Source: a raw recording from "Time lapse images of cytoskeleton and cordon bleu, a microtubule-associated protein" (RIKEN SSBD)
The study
The authors ask how microtubules affect condensate formation and actin assembly by the actin nucleator Cobl (cordon-bleu) at epithelial junctions. The collection combines live-cell confocal and FRAP recordings with cell-free assays of purified proteins.

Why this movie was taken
It is the collection's one recording of EB1 with ZO-1, and probably documents microtubule growth relative to junctions (purpose inferred); Cobl is not labelled here. Live Eph4 mouse mammary epithelial cells transiently express Venus-EB1 (green; growing microtubule plus ends) and mCherry-ZO-1 (magenta; tight junctions). No treatment is recorded. Single panel, spinning-disk super-resolution confocal; whether it is one plane or a projection is not stated. 37 frames, 3 s apart, 0 to 108 s (interval from the archive; no times in the file). Field 41.6 µm, 0.058 µm per pixel. Images were lightly smoothed and shrunk, with one fixed linear contrast per channel and no bleach or drift correction, so fading of the signal need not be biological. Green is brighter overall in the first frame in the raw data too. Expression may differ between cells.

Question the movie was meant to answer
Where do growing microtubule plus ends appear and how do they move in these cells, relative to the ZO-1-marked junctions?

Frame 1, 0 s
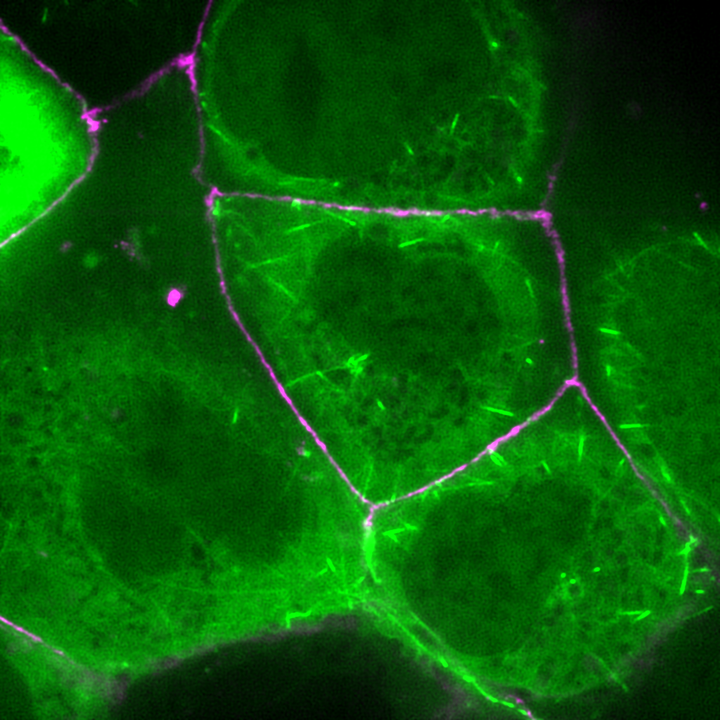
These Eph4 cells form an epithelial sheet sealed by tight junctions, where ZO-1 scaffolds the junctional membrane proteins and links them to actin. Inside each cell, microtubules grow and shrink from their plus ends. From other work, EB1 binds the newly added, GTP-like tubulin and leaves as that lattice matures, so each comet reports a growing end, not a whole microtubule. The movie can therefore ask whether growth reaches the junctions and whether ends stop there, turn along them or pass by. Cobl itself is not visible.

The sheet is intact at the start: ZO-1 draws thin, nearly continuous borders that meet at cell vertices. EB1 marks many dashes about 1–2 µm long around the nuclei, in the cytoplasm and close to junctions, several touching the ZO-1 line of the central cell. They point in varied directions, as expected if microtubules do not all radiate from one centre, but growth direction cannot be read from one frame. Fainter long filaments, and the bright strands along the lower cell edges, may be EB1 on microtubule lattices or bundles, perhaps favoured by overexpression. Expression is uneven: one cell at the left edge is too bright to resolve comets. Where ZO-1 fades along the lower borders, the junction probably leaves the focal plane.

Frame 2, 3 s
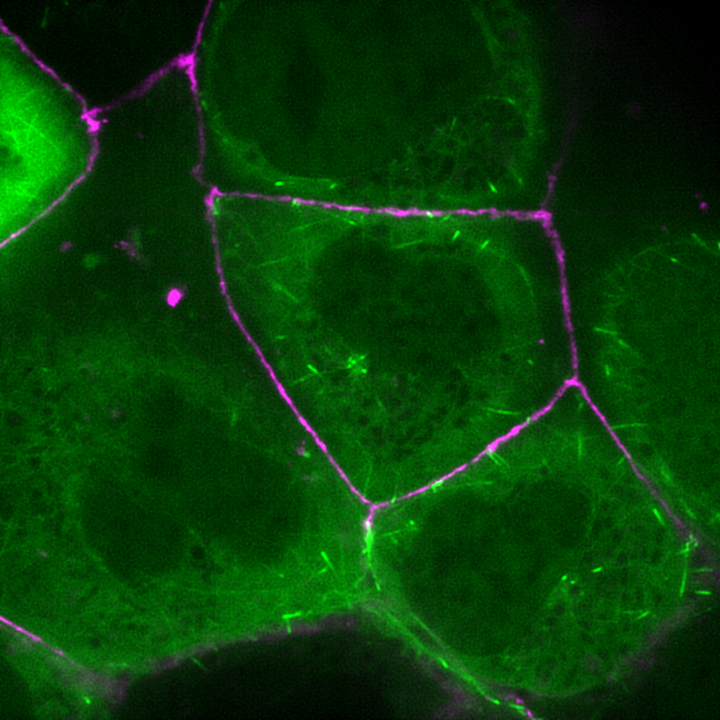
Microtubule ends are turning over within seconds. In 3 s many of the sharp EB1 dashes in the central cell and its upper neighbour have gone or been replaced by others nearby. This is expected if EB1 dwells only briefly on new tubulin. At typical rates from other cells (0.1–0.3 µm/s), an end would advance less than 1 µm between frames, but neighbouring comets are too similar to pair confidently, so direction remains open. The ZO-1 image is exactly the same in both frames, so it is a fixed map of where the junctions lie, not a record of whether they moved.

Fainter, longer filaments near the left border of the central cell hold their place, supporting EB1 on existing lattice. The very bright left-hand cell now shows similar filaments, since its signal is no longer saturated; the general EB1 dimming is probably not biological. EB1 spots remain beside the central cell's upper-left vertex and upper border, perhaps paused or successive ends. The cluster beside its nucleus also persists, possibly an organizing site.

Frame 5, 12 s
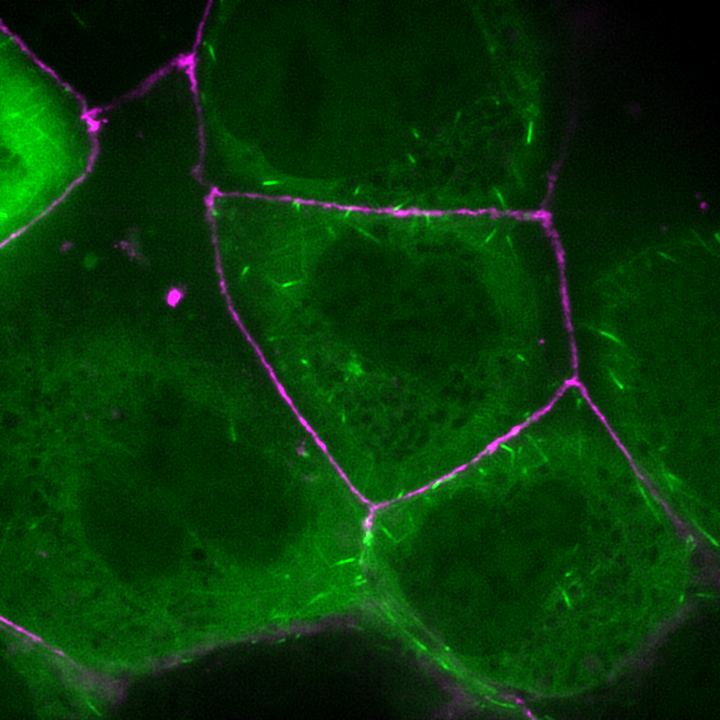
Microtubules probably keep growing out of a local site beside the central cell's nucleus, while some ends linger near its junctions. EB1 spots that were clustered at 3 s form a small ring around this site at 6 s, then give way to a dimmer, fuzzy focus by 12 s, when separate spots lie farther out. This pattern strengthens the idea of an organizing centre, probably the centrosome, releasing ends in bursts, although the outlying spots cannot be traced back to it. A similar changing cluster in the lower neighbour may be another.

At the upper border, an end-on EB1 dash abuts the ZO-1 line at 6 and 9 s and is fainter by 12 s, as if growth stalled and EB1 was lost; it could also have left focus. Another spot there keeps its place from 3 to 12 s, which suggests anchoring or successive arrivals at one site. On the lower border EB1 instead stretches along ZO-1 over the same period, as slow growth along the junction would do. Whether the junction responds to these contacts cannot be judged, because ZO-1 is a still image.

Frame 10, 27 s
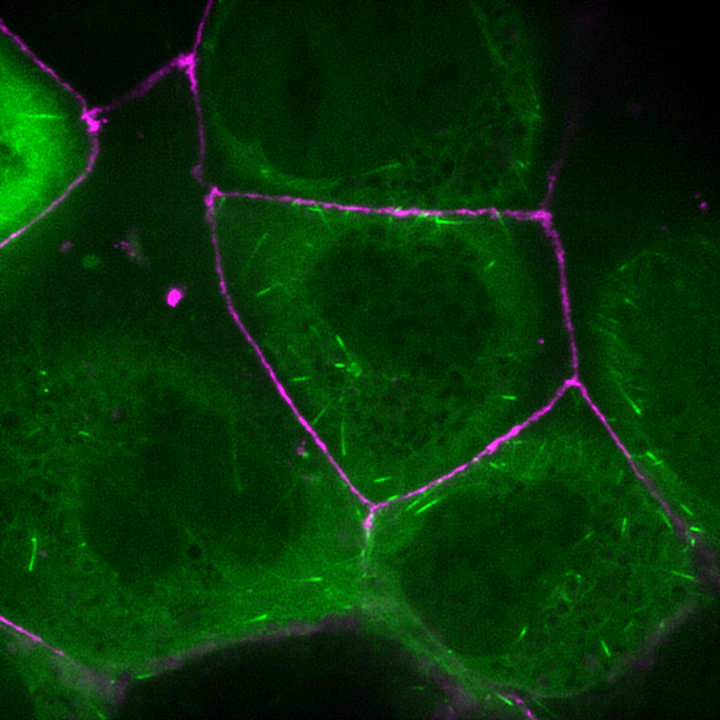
Microtubule growth can now be followed directly, and it runs both outward from the perinuclear sites and along the junctions. From the central cell's focus, one EB1 arm is attached at 15 s, separates by 18 s and advances toward the upper left until 27 s at about 0.1 µm/s; a second short arm emerges on the left at 27 s. These are the first ends seen leaving the site, as expected of an organizing centre. Another end, whose origin is not seen, grows from below the focus toward the lower vertex. In the lower neighbour one creeps along the nucleus away from its cluster. In the left neighbour one end advances about 3 µm in 15 s (roughly 0.2 µm/s), with a faint EB1-decorated filament behind it.

Beside the shared lower border, ends in the lower neighbour align with ZO-1 and move toward the vertex, still bright with EB1 at 27 s, so growth is probably guided along the cortex rather than stopped there. Farther along that border, steeper ends gather by 18–21 s and fade by 24 s, which fits arrest, catastrophe or loss of focus.

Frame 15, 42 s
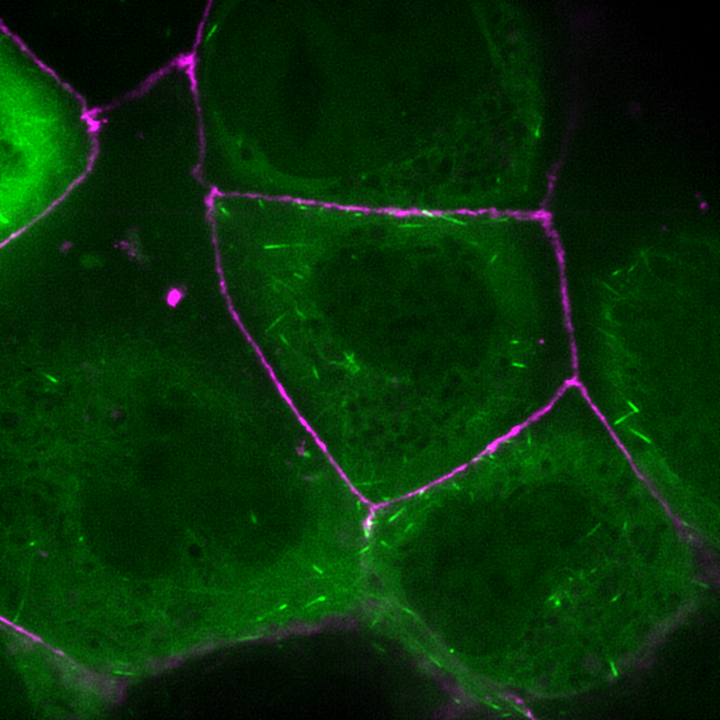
Microtubule ends reaching the cell edge now show more than one fate, while the perinuclear site keeps its aster-like form. A second end in the left neighbour grows toward the ZO-1 border at about 0.25 µm/s until 36 s, then slows to roughly half that and touches the ZO-1 line by 42 s with EB1 still on its tip. Growth that slows on approach fits resistance or capture at the cortex. In the central cell, one end creeps toward the left border just above the lower vertex at roughly 0.15 µm/s, touches it by about 36 s and dims. Another reaches the same border higher up by 30 s and loses its EB1 by 36 s, whereas the end that was heading for the vertex fades about 1 µm short of ZO-1. Contact is therefore followed by EB1 loss in some cases, but is not required for it.

Other ends run parallel to the upper border, still bright, consistent with cortical guidance. The left arm of the nuclear focus lengthens to 33 s, and by 42 s the focus is star-shaped, with short EB1 arms, strengthening the organizing-centre reading. In the lower neighbour, its cluster brightens at 36–39 s, perhaps another burst of growth.

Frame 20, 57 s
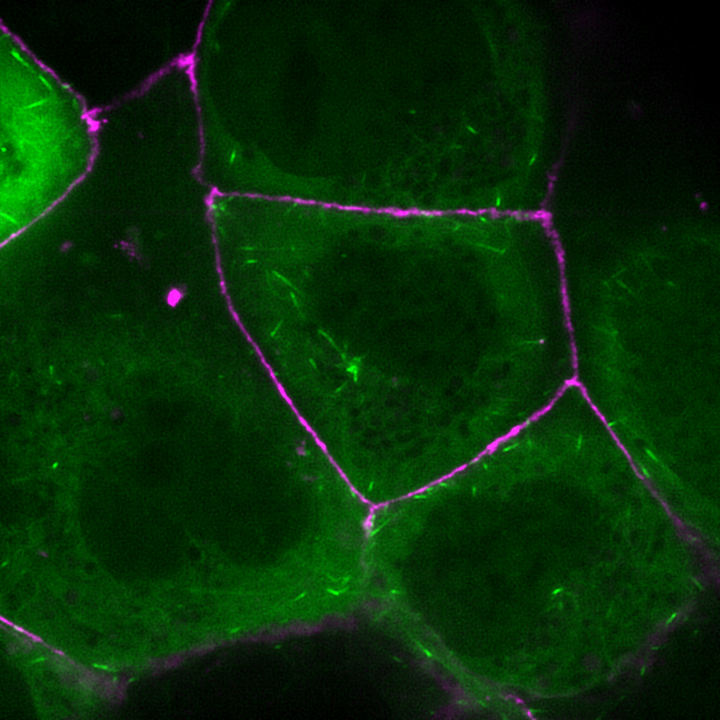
Microtubule growth from the central cell's perinuclear focus surges again, supporting repeated bursts from an organizing centre, probably the centrosome. The focus weakens at 45 s, gains bright EB1 spots at 48 s and stays bright to 57 s. An EB1 end lies just outside it at 48 s and advances about 1.4 µm toward the upper left by 57 s, joined to the focus by a faint filament. More dashes fill the cytoplasm on that side, though few can be traced back. At the upper-left vertex, EB1 streaks fan out by 51–54 s and shorten to spots by 57 s. EB1 never leaves the vertex, so ends persist there or replace one another.

In the upper neighbour, one end moves toward the left border until 51 s; by 57 s a steep dash sits at the place it reached, still almost 2 µm from ZO-1. This may be one end bending or a second end starting there. In the central cell, a horizontal end stalls before reaching the left border and its track dims by 48–51 s, then carries a bright dash at 54 s, suggesting renewed growth or a second end on the same path. In the left neighbour, EB1 stays at the ZO-1 contact made earlier, as if growth is held there. In the very bright left-hand cell, dashes now align with ZO-1.

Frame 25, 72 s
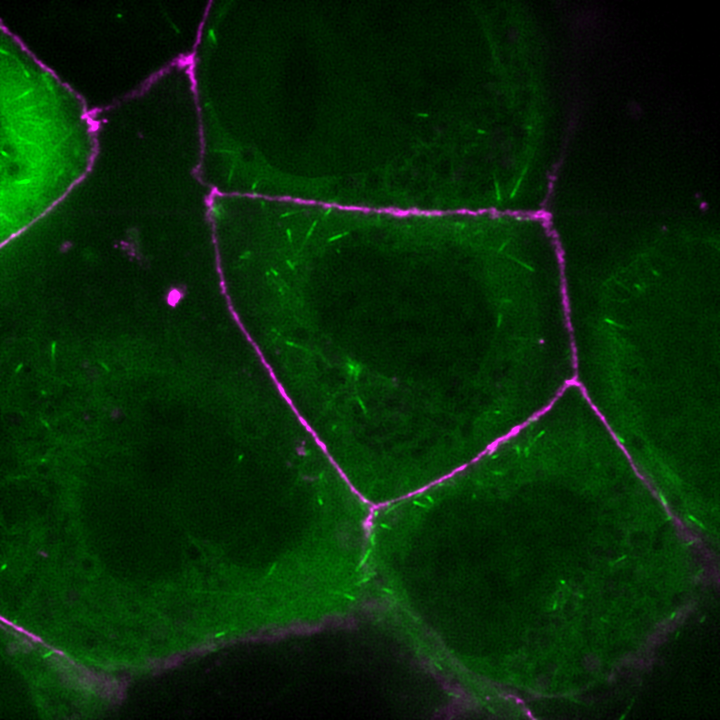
Microtubules again grow out of the central cell's perinuclear focus, and here departure is clearest. Two EB1 ends leave it in succession. One extends toward the left border from about 60 s at nearly 0.2 µm/s and fades by 66–69 s. A short arm next to the focus then separates toward the lower border, and by 72 s it too is dimming. The focus itself loses only part of its EB1, so the burst eases rather than ends.

Other ends travel along the junction. Under the central cell's lower border, one bright end runs about 1.7 µm along the ZO-1 line between 57 and 72 s, toward the lower vertex, at roughly 0.12 µm/s. In other work, cingulin joins the apical microtubule network side by side to tight junctions (PMC6195624), so such guidance is plausible, though untested here.

Near the right border, one end bends outward and gains about 2 µm (0.13 µm/s), leaving a faint filament. Another reaches the ZO-1 at the lower vertex by 63 s, stays until 69 s and is nearly gone at 72 s. That fits brief capture or stalling, then EB1 loss, though loss of focus remains possible. In the upper neighbour, two ends point steeply at the upper border.

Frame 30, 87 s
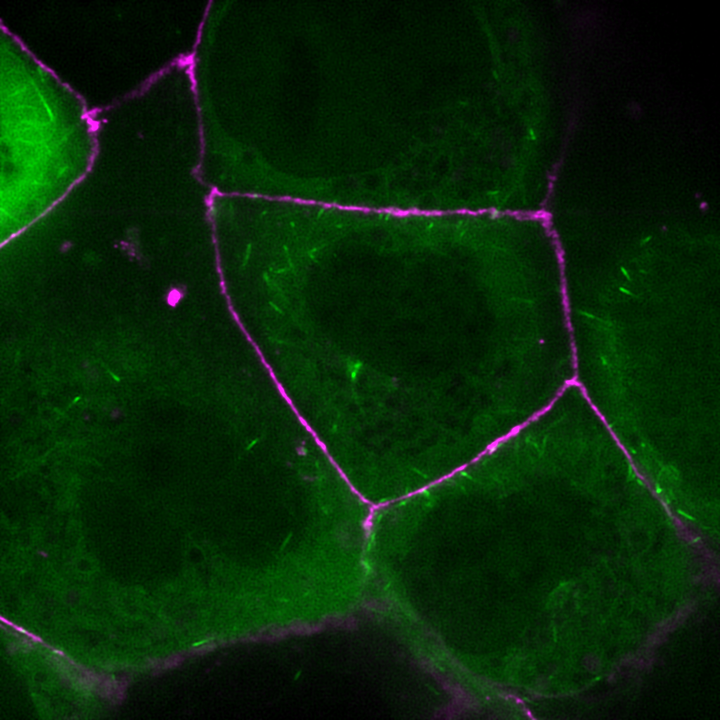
Microtubule ends crowd both sides of the central cell's lower border, and the steep ones then lose EB1, repeating the cycle seen at 18–24 s. In the lower neighbour, short dashes multiply just beneath ZO-1 by 75–81 s, many steep to it. By 84–87 s the steep ones thin to faint, sometimes V-shaped filaments, while EB1 spots and dashes remain on the ZO-1 line. Growth probably stalls there with some lattice surviving, although focus loss is possible.

Of the ends aimed at the upper border, one fades by about 84 s while another reaches the ZO-1 line by 87 s. In the right neighbour, one end advances toward the central cell's right border, about 1.6 µm in 15 s, and is still bright roughly 0.6 µm short of it at 87 s. In the very bright left-hand cell, a long comet grows obliquely past ZO-1 near a vertex, its distance widening from about 1.1 to 1.7 µm, so it passes the junction rather than being held against it.

The central cell's focus stays bright throughout, strongest at 78–84 s. The lower neighbour's cluster also peaks at 81–84 s and then fades by 87 s.

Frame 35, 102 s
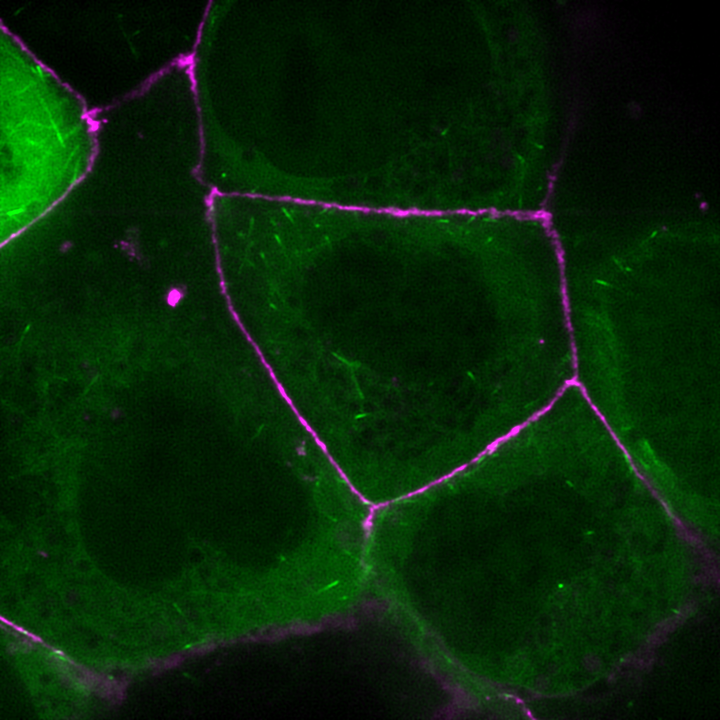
Microtubule ends clear from the cytoplasm beneath the central cell's lower border but stay on the junction itself. The steep dashes thin out after 87 s, whereas EB1 along the ZO-1 line increases to about 96 s and is still there at 102 s. Several of these spots creep toward the lower vertex at about 0.1 µm/s (one covers roughly 1 µm from 90 to 102 s), so ends probably grow along the junction, although sliding of whole microtubules could look the same.

The central cell's perinuclear focus stays bright to 90 s, dims at 93 s, then regains spots at 96 s and opens into two diverging arms by 99–102 s. One arm grows toward the upper left and the other downward, each at about 0.2 µm/s, with the downward end already a separate spot just below the focus at 96 s. This is a clear aster-like release of ends. A bright horizontal dash beyond the downward arm at 102 s lies across its direction and was already faintly present at 99 s, so it probably belongs to another microtubule.

The lower neighbour's filaments fade. Near the upper-left vertex, short dashes persist or are replaced, many steep to the upper border.

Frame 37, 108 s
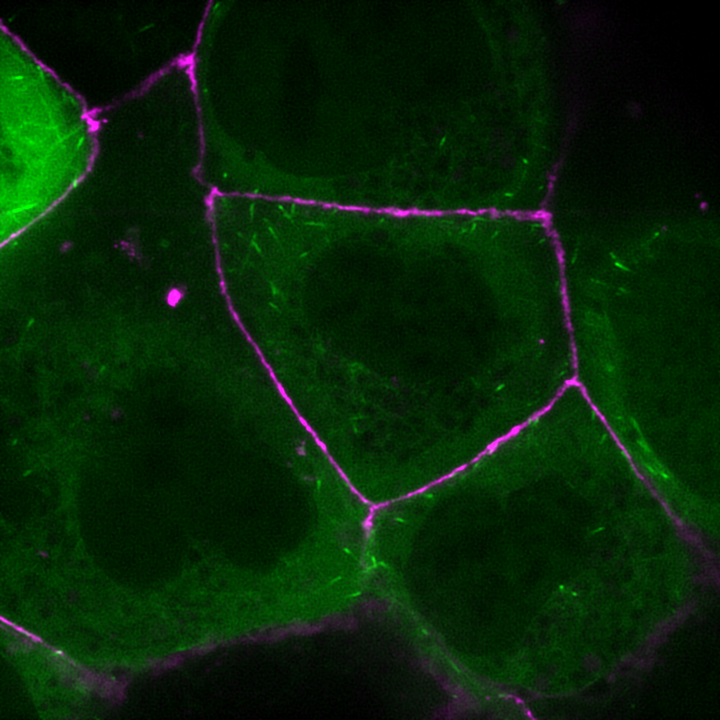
Microtubule growth thickens toward the central cell's upper-left side as its perinuclear aster disperses. The diverging arms beside the nucleus are faint by 105 s, leaving a haze at 108 s, the weakest state of the focus so far. Such a loss fits the end of a burst, although several ends leaving focus together could look the same. The lower neighbour's cluster instead gains a second EB1 spot, so the two sites are not synchronized.

Near the central cell's upper-left vertex, EB1 dashes multiply by 105–108 s, some steep to the upper border and one parallel beneath it. In the upper neighbour, a short dash parallel to that border appears at 108 s, about 1 µm inside it. A similar dash occupied the same place at 84–96 s, so this is probably renewed growth on a repeated path, not an end deflected by the junction. Dashes also gather around the short junction below the lower vertex.

Over the whole movie, ends reach, stop near or follow junctions. Whether the junctions move or remodel in response cannot be judged, because ZO-1 is one still image; nor can it be judged whether the ends deliver anything that regulates Cobl.

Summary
These Eph4 cells hold a microtubule array that renews itself within seconds, seen here against a fixed map of their tight junctions. EB1 binds freshly added tubulin, so its comets report growing plus ends. Many were replaced between 0 and 3 s, and most that could be followed advanced at about 0.1–0.25 µm/s. In the central cell, a focus beside the nucleus, probably the centrosome, gained and lost EB1 repeatedly: bright at 3–6 s, weaker around 18 s, strongest at 51–57 s, still bright to 90 s, dim at 93 s, aster-like at 99–102 s and faint at 105–108 s. Ends visibly left it at 15–33 s, 48–57 s, 60–72 s and 96–102 s. Ends elsewhere grew toward or along the borders, where some ran parallel to ZO-1 (12–27 s, 57–72 s, 90–102 s) and others lost EB1 at or just short of it (30–42 s, 63–72 s). Steep ends gathered under the lower border and thinned twice (18–24 s, 72–90 s), while EB1 on the junction line itself stayed to 102 s. The ZO-1 image is identical in every frame of this file, so junction movement or stability cannot be read from it. The general EB1 dimming need not be biological.

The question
The movie answers this partly. Growing ends appear beside perinuclear foci, throughout the cytoplasm and near junctions; departure from a focus is clearest at 60–72 s and 96–102 s. Most ends cannot be traced to an origin. Toward the borders, ends approach and lose EB1 on ZO-1 (6–12 s, 27–36 s, 63–72 s), slow and keep EB1 at the contact (left neighbour, 36–57 s), fade about 1 µm short (by 33 s) or creep along the junction (57–72 s, 90–102 s). Junctions are therefore one destination among several; preferential targeting was not measured. Distances to ZO-1 assume that the borders kept the position shown in the still image; the EB1-filled cytoplasm shows no whole-field drift, which supports that but does not prove it. The 3 s interval, crowded comets and possible focus loss leave pausing, shortening and departure hard to separate. Effects on junctions, Cobl or actin cannot be judged.

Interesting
1. The central cell's focus brightens and fades repeatedly, and its course shows no correlation with the lower neighbour's cluster. Nucleation or release may be intermittent within each cell. Confidence is moderate, because focus drift could mimic it. Fast volumetric imaging with a centrosome marker and comet counts would test this.

2. Faint filaments remain after the bright EB1 tip fades (central cell near the lower vertex, 33–39 s; lower border, 84–87 s). Ends may pause near the cortex with their lattice intact, or overexpressed EB1 may coat old lattice. Confidence is moderate that filaments persist, low on the cause. Endogenously tagged EB1 with a tubulin label would separate these.

3. Ends beneath the lower border creep along ZO-1 toward one vertex, at about 0.12 µm/s (57–72 s) and 0.1 µm/s (90–102 s). Cortical actin, existing microtubules or a junctional linker could guide them; cingulin is known to join apical microtubules side by side to tight junctions (PMC6195624). Confidence is moderate that they follow the border, low on the cause. Imaging tubulin with a live ZO-1 channel, then removing cingulin or disrupting actin, would test this.

